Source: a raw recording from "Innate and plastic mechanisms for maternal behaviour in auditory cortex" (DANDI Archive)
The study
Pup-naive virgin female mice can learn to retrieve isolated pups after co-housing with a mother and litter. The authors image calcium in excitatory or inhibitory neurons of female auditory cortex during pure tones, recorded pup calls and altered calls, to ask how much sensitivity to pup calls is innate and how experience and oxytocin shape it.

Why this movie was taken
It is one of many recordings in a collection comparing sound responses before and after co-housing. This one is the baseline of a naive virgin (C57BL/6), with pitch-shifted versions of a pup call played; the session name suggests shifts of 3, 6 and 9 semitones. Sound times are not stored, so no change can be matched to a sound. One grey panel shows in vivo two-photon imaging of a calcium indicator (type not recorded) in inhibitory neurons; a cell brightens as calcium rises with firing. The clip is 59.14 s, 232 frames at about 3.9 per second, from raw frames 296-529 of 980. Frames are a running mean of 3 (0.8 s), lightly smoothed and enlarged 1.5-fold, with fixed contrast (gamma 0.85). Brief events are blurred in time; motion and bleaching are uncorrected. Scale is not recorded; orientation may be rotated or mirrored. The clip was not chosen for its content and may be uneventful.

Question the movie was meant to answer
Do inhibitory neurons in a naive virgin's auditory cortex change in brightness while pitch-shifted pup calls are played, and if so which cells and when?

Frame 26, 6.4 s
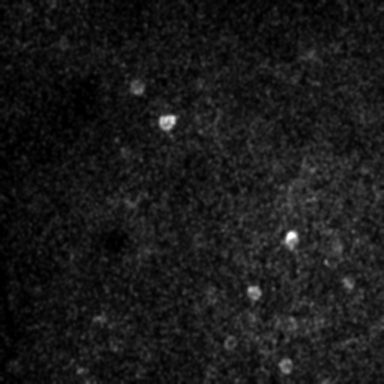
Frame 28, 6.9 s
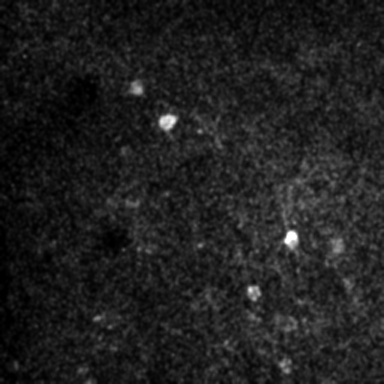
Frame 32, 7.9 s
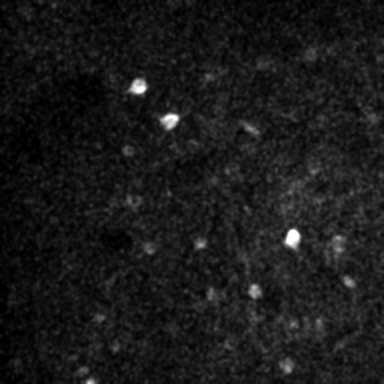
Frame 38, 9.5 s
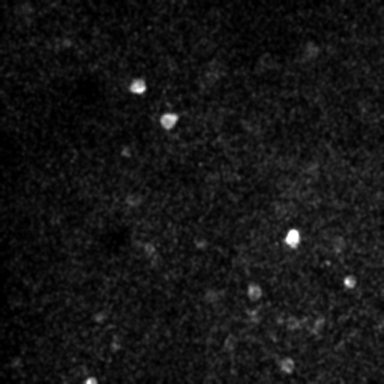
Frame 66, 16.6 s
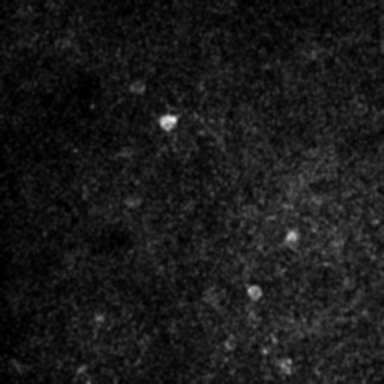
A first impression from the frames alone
One inhibitory neuron may be phase-locked in opposition: quiet during each neuropil surge, peaking about three seconds later. The frames and the times in the notes put this cell's peaks near 9.2, 20.0, 30.0, 40.2 and 50.9 s, about 2.8-3.5 s after five consecutive surge onsets. The notes credit the last peak to movement and call the others late. It is weak or falling at 6.9, 17.2, 27.1, 37.4, 47.6 and 57.9 s, and the drops from 25.9 to 27.1 s and from 47.1 to 47.6 s occur while the neuropil rises. Inference: other interneurons suppress the cell at the sound and it then rebounds, or it answers sound offset or later arousal. Interneurons inhibiting one another is established in cortex. Counter-evidence: it was also active near 1 s and 25 s, stayed on for many seconds after 40 s, and moved out of focus near 50 s.

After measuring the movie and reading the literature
Late inhibitory neuron follows neighbours; suppression remains unproven
In a mouse played pup calls, one inhibitory brain cell brightened about three seconds after each of five regular waves of background activity, along with some neighbouring cells, but whether the wave first silences it cannot be settled from these clips.

Tests that would decide this could not be run: the full unsmoothed 980 frames, sound times, pupil or running, and cell type. Suppression is therefore unresolved.

SEEN. Neuropil surges recur every 40 frames (10.24 s), which looks like a stimulus clock; that they are sound responses is inference. One interneuron gains brightness in 5 of 5 testable surges, peaking 3.1-3.6 s after half-rise. This survives every neuropil coefficient (p about 0.01) and narrowly passes correction over 19 regions (p 0.042). It exceeds its pre-surge level in only 4 of 5, and surge timing alone predicts its trace poorly out of cycle (R2 0.02).

SHARED. Nine of 18 other regions correlate with it at r 0.49 or more; 5 of 18 share the late rise in at least 3 of 5 cycles; all nine fall at surge 5 by 40-83%. Five of them predict it out of cycle (R2 0.70). Letting neighbours lead by up to 1 s weakens the surge-timed residual from p 0.001 to 0.070. Against this reading, no neighbour from the group passes family-wise rhythm correction, and the residual still gains late in 5 of 5.

THE DIP. In the main movie it is not significant (p 0.10, or 0.185 unsubtracted) and rests on cycles 3 and 5. But the test finds an injected 30% dip only 25% of the time, so it cannot exclude one. Cycle 3 fell before the surge; cycles 1 and 5 fell at about onset, within the smoothing. In a tone movie of the same field, the cell fell at 5 of 5 surges on a 20-frame clock (p 0.02; 0.05 unsubtracted), a choice made after seeing the peaks and the lowest of 13 cells. Pooling all surges showed no dip. No late rise followed tones, which speaks against a general rebound. Two movies of another mouse gave no more late cells than chance, and no dips.

ARTEFACTS. The three-frame mean shifts times by about 0.3 s and cannot create a 3 s delay. The excerpt limits the count to five cycles. Displacement made the 50.2 s notch; focus may also have shaped cycle 5.

MECHANISM is untested. Shared arousal or small movements after sound fit the nearest opened paper, PMC13326863 (excitatory cells, behaviour recorded), and PMC9905016. VIP delays are milliseconds. What remains new is one cell, one mouse, five events. The source paper could not be opened.

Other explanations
1. Sound-driven suppression of this cell, with or without rebound, about 20%. For: steep falls at onset in cycles 1 and 5; 5 of 5 falls at tone-clock surges; the main dip test too weak to exclude it. Against: main dip p 0.10-0.185; raw signal rises in cycles 2 and 4; decay rate ordinary; most falls in both movies start from a spontaneous peak, so regression to baseline can mimic it. The rebound part in particular: no late gain in tones; dip depth against late gain rho -0.6 (p 0.28, n=5), wrong sign but uninformative.
2. Private late or offset response, about 12%. For: half-rise 1.5-2.1 s in 4 of 5 (3.1 s in the fifth), family-wise p 0.042, residual late gain 5 of 5. Against: surge-only R2 0.02, lagged residual p 0.070, sound end unknown.
3. Chance alignment of slow spontaneous activity, about 5%.
4. Focus or motion, about 3% for the whole pattern. It did shape the 50.2 s notch and possibly cycle 5 (crescent outline). ring254 shows no late gain; c287 and the bright cell do not follow in more than 2 of 5 cycles.
5. Neuropil over-subtraction makes the small dips of cycles 2 and 4 but not cycles 3 and 5, nor the late rise.

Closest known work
NEAREST, PMC13326863 (passages opened): sound-evoked and spontaneous whisking, pupil and two-photon imaging in mouse auditory cortex. Same: slow state signals mixed with sound. Differs: excitatory (CaMKII) cells, behaviour recorded. Left as new: one interneuron's peak about 3 s after presumed pup-call surges, seen in one animal and one clip.
PMC9905016 (passages opened): sounds evoke stereotyped movements and arousal that predict shared activity; visual cortex, spikes.
PMC10216262 (passages opened): arousal and running change somatostatin cells in auditory cortex; no late call response in the passages read.
PMC5946730 (passages opened): running and stimulus reshape interneuron interactions, visual cortex.
PMC4460767 (passages opened): auditory VIP cells respond later by 7.5-10.6 ms, not seconds.
PMC9525174 (passages opened): offset responses including PV and SST cells, nearly all transient.
PMC6751373, PMC8058405: seen in search only.

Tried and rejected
Surge clock as main driver: cross-validated R2 0.02, despite family-wise p 0.042; amplitudes and baseline vary. Movement as sole cause: R2 -0.01. Neuropil coefficients 0, 0.5, 0.7, 1: late gain stays, main-movie dip never significant. My own earlier arguments withdrawn on checking: that falls start 1-1.5 s before the surge in three cycles (true only of cycle 3), that the dip test is sensitive to 30%, that dip depth refutes rebound (n=5, p 0.28), and that the tone movie shows no dip. Could not be run: all 980 raw frames unsmoothed, sound alignment, pupil or locomotion, cell-type labelling.

